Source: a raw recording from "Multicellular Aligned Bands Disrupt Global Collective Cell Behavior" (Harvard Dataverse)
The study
The authors confine primary pig aortic valve interstitial cells (cell type inferred from the paper; files are unlabelled) to microcontact-printed circular collagen islands, nominally 400 µm across, on polyacrylamide gels of about 20 kPa, and study their collective behaviour.

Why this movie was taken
It is one of many untreated islands imaged about daily on culture days 1-4; other experiments used time-lapse or calcium depletion. Medium was DMEM with 10% FBS, changed every 48 h per the paper. Single panel, 10x phase contrast (grey), about 1 µm per pixel (inferred). No fluorescence is shown; a caspase dye was reportedly added before imaging. Four frames: 0.0, 27.4, 50.8 and 80.1 h, counted from day 1, about 24 h after seeding. Single cells cannot be followed between frames. The island was relocated and cropped each day, so position, focus and contrast vary; black margins lie outside the camera field. Frames were background-flattened and shown at one fixed contrast.

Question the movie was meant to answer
How do the arrangement of the cells and the form of the group on a confined circular island compare from day to day?

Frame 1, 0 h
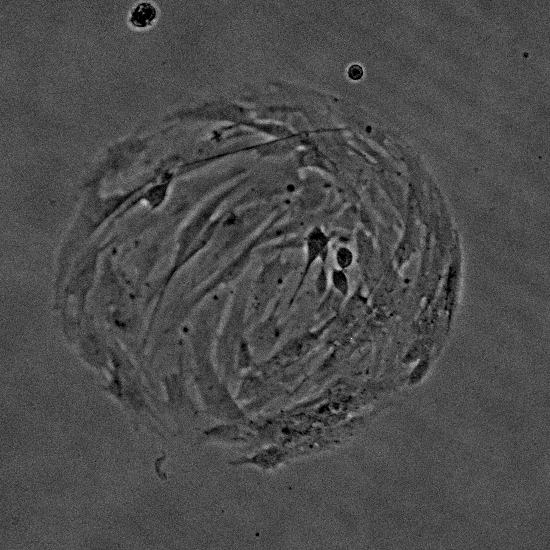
Valve interstitial cells are the fibroblast-like cells that maintain the collagen-rich matrix of the aortic valve leaflet. In other work, stiff gels [PMC9472021] and TGF-β [PMC9205485] push them toward a contractile myofibroblast state. Here they should grip the printed collagen through integrins and pull on it with actomyosin, while cadherin junctions can pass tension between neighbours. The bare gel around the print offers little adhesion, so cells reaching the collagen edge should tend to turn along it, as other fibroblasts do a day after seeding on printed circles [PMC8478414]. The experiment asks how crowding, alignment and shared tension shape the group over days.

About a day after seeding, the cells have already attached, spread and joined into a thin, nearly continuous sheet that fills a roughly round area about 380 µm across. Rim cells lie mostly along the edge, most closely at the upper right, while interior cells run in oblique, gently curving bundles, steeper in the lower half. Alignment is therefore probably set by the boundary outside and by neighbour contact inside. The lower margin is more ragged and granular.

A few compact, phase-dense cells sit off-centre, one with a long tapering process, and another near the upper-left rim sends a very long thin process across the sheet. They may be poorly spread, lying on top of others, preparing to divide or dying; without the caspase signal, shape cannot decide. The sheet shows no hole or gathered mass yet.

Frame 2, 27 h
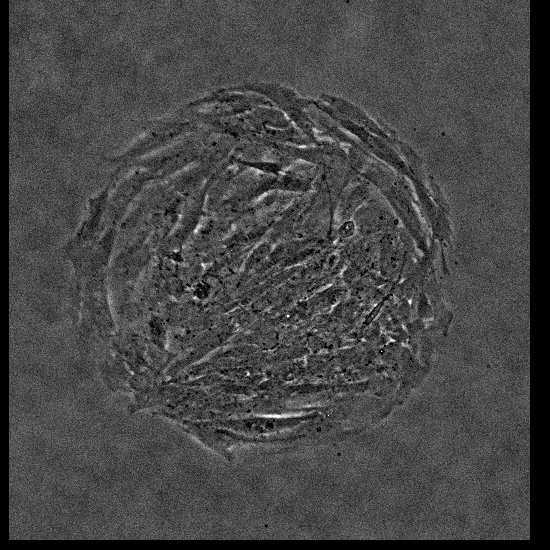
The sheet has held together for another day, and its cells now look more tightly packed, while both the interior and the rim are being reorganised. The interior is still oblique but has swung toward the horizontal by roughly 20°, most in the lower half, so the bundles are not fixed by their first arrangement. Long cells lie in overlapping, edge-following layers along the upper and upper-right rim, and elongated cells now run along the lower margin that was ragged before. Contact guidance by neighbours could hold the interior cells to a shared axis while the boundary turns outer cells, and the new edge-following cells below may have drawn the lower interior round with them. Division is a likely source of the crowding, but no division is caught, and sharper focus may add to the finer, more granular texture.

The outline is less smooth: the lower-left edge runs nearly straight between pointed corners, and the right side is notched, with shorter, less orderly cells. Contractile cells pulling between firm adhesions could produce this, as could patchy attachment. The group's footprint is only about 5% smaller, close to the tracing error, so there is no clear retraction.

The compact off-centre cluster is gone; its cells may have spread, moved or detached. A few other rounded or spindle-shaped cells remain, their state unknown.

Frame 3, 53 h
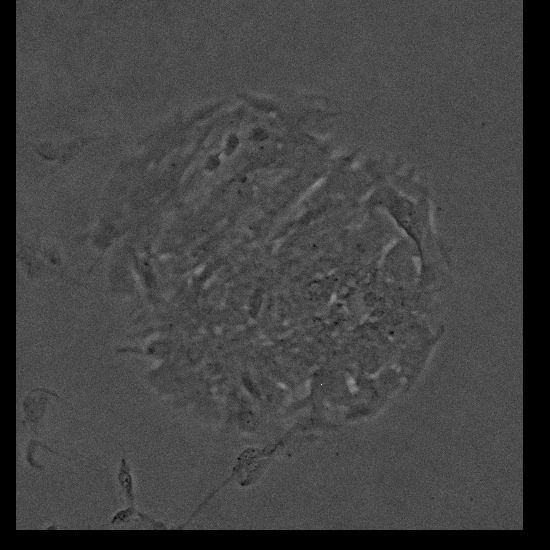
By about 51 h the group has begun to give up ground on its left flank, while it remains one broad sheet with no hole or gathered mass. Its footprint is roughly 15% smaller than at 27 h; about two-thirds of the loss lies along the left and lower-left margins, where the edge sits tens of micrometres farther in and the pointed corners are gone. Soft focus may hide some thin edge cells, but the right margin has hardly moved. Local retraction under tension, or cells leaving, could explain this. A cell on the lower-left edge points outward with a stretched process, as a cell still holding its old attachment might.

Confinement is also leaky. Spindle-shaped and spread cells now sit on gel that was bare at 27 h, and beyond the lower margin a chain of cells is linked to the group by a long, thin process. Some probably crawled out, perhaps on serum proteins or matrix the cells deposited; detached cells could also have resettled.

The oblique interior axis keeps its 27 h direction, most clearly in the upper half, as neighbour guidance would predict, but the rim bands and lower bundles are harder to trace. Softer focus prevents calling that lost alignment. A large spread cell now curves along the right rim, and the compact dark bodies near the upper margin are of unknown state.

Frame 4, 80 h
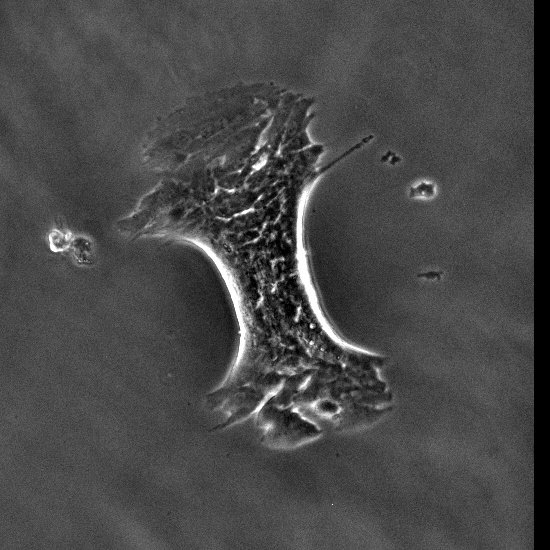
Between about 51 and 80 h the sheet failed on two opposite sides and drew itself into a dense, hourglass-shaped bridge covering about half its former area. Its top-to-bottom span is nearly kept, while the waist, a little over 60 µm across, is about one-fifth of the former width. Contractile tension probably exceeded adhesion along the left and right margins, so the cells there let go and the group shortened inward, while the two ends still grip the print. In other work, fibroblast sheets on soft printed circles also retract, and the same cells need contractility and cell-cell adhesion to build up collective tension [PMC8478414]. The smooth, inward-curving free edges fit a tissue under tension between anchors, and their bright halos suggest it has thickened or lifted. The left flank had already drawn in by 51 h, but with one frame a day, which side gave way fully first, and how fast, is unknown.

Flatter, spread cells persist at both ends, and the upper one keeps an oblique axis. In the waist, single cells cannot be resolved, but the fine texture runs nearer the length of the bridge than the old oblique direction, as expected if cells are pulled into line between the two anchors. A thin spike at the upper right and isolated bodies on the vacated ground, with a rounded pair beyond the left side, may be retraction remnants or stranded cells. Loss of cells or adhesion, including by apoptosis, could have started the failure; no caspase signal is shown.

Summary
Valve interstitial cells should grip printed collagen, pull on it and on one another, and hold a sheet only while adhesion at the rim withstands that pull. Related fibroblast sheets on soft printed circles do retract [PMC8478414]; no force or protein was measured here. At 0 h, about a day after seeding, spread cells already formed a thin, nearly continuous round sheet, with edge-following cells outside and oblique, curving bundles inside. By 27 h the cells looked more tightly packed, layered along the upper rim, the interior axis had swung by roughly 20°, and the outline had become angular and notched. By about 51 h the sheet was still broad, but its footprint was roughly 15% smaller, mostly through its left and lower-left margins, and cells sat on formerly bare gel. By 80 h the left and right sides had pulled in, leaving a dense hourglass bridge, about half the 51 h area, between two spread ends. Tension probably overcame local adhesion, although cell death or patchy collagen could have helped. The collapse itself fell between frames.

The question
The movie answers this partly. The group's form is clear: a round sheet at 0 h, a more crowded, uneven sheet at 27 h, a broad sheet drawn in on its left flank at about 51 h, and a narrow-waisted bridge at 80 h. Cell arrangement is less clear. Edge-following cells and an oblique interior axis show at 0 and 27 h, with the axis turning between them. It holds its 27 h direction at about 51 h, best seen in the upper half, but soft focus hides much of the rim. At 80 h an oblique axis remains mainly in the upper end; in the dense waist single cells cannot be resolved, though the texture runs more along the bridge. This collapse is not the rule on this timescale: three other untreated islands of the series were still broad, round sheets at 80 h. One image a day does not show the mechanism.

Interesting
1. The sides that failed by 80 h face within about 10-25° of the oblique cell axis at 27 and 51 h, and include the lower-left and right margins already irregular at 27 h. Two of the three sister islands show smaller clefts or notches near both ends of their own cell axis at 80 h. Aligned cells may load the rim most at the ends of their axis. Confidence is low to moderate: few islands, and crop orientation is assumed constant. Test: map alignment and traction across many islands, then compare with where they detach.

2. Cells on bare gel at about 51 h are largely missing from those places at 80 h. Their adhesion may be weak and transient, or they may have moved, died or been washed away. The absence is fairly clear, the cause is not. Test: time-lapse across medium changes, with fibronectin and death stains.

3. The 80 h waist has smooth, bright, concave edges, whereas the ends stay flat and ragged. Edge cells may share a contractile actin cable. Confidence is moderate for tension, low for a cable. Test: actin and myosin staining, z-stacks and laser cutting of the edge.

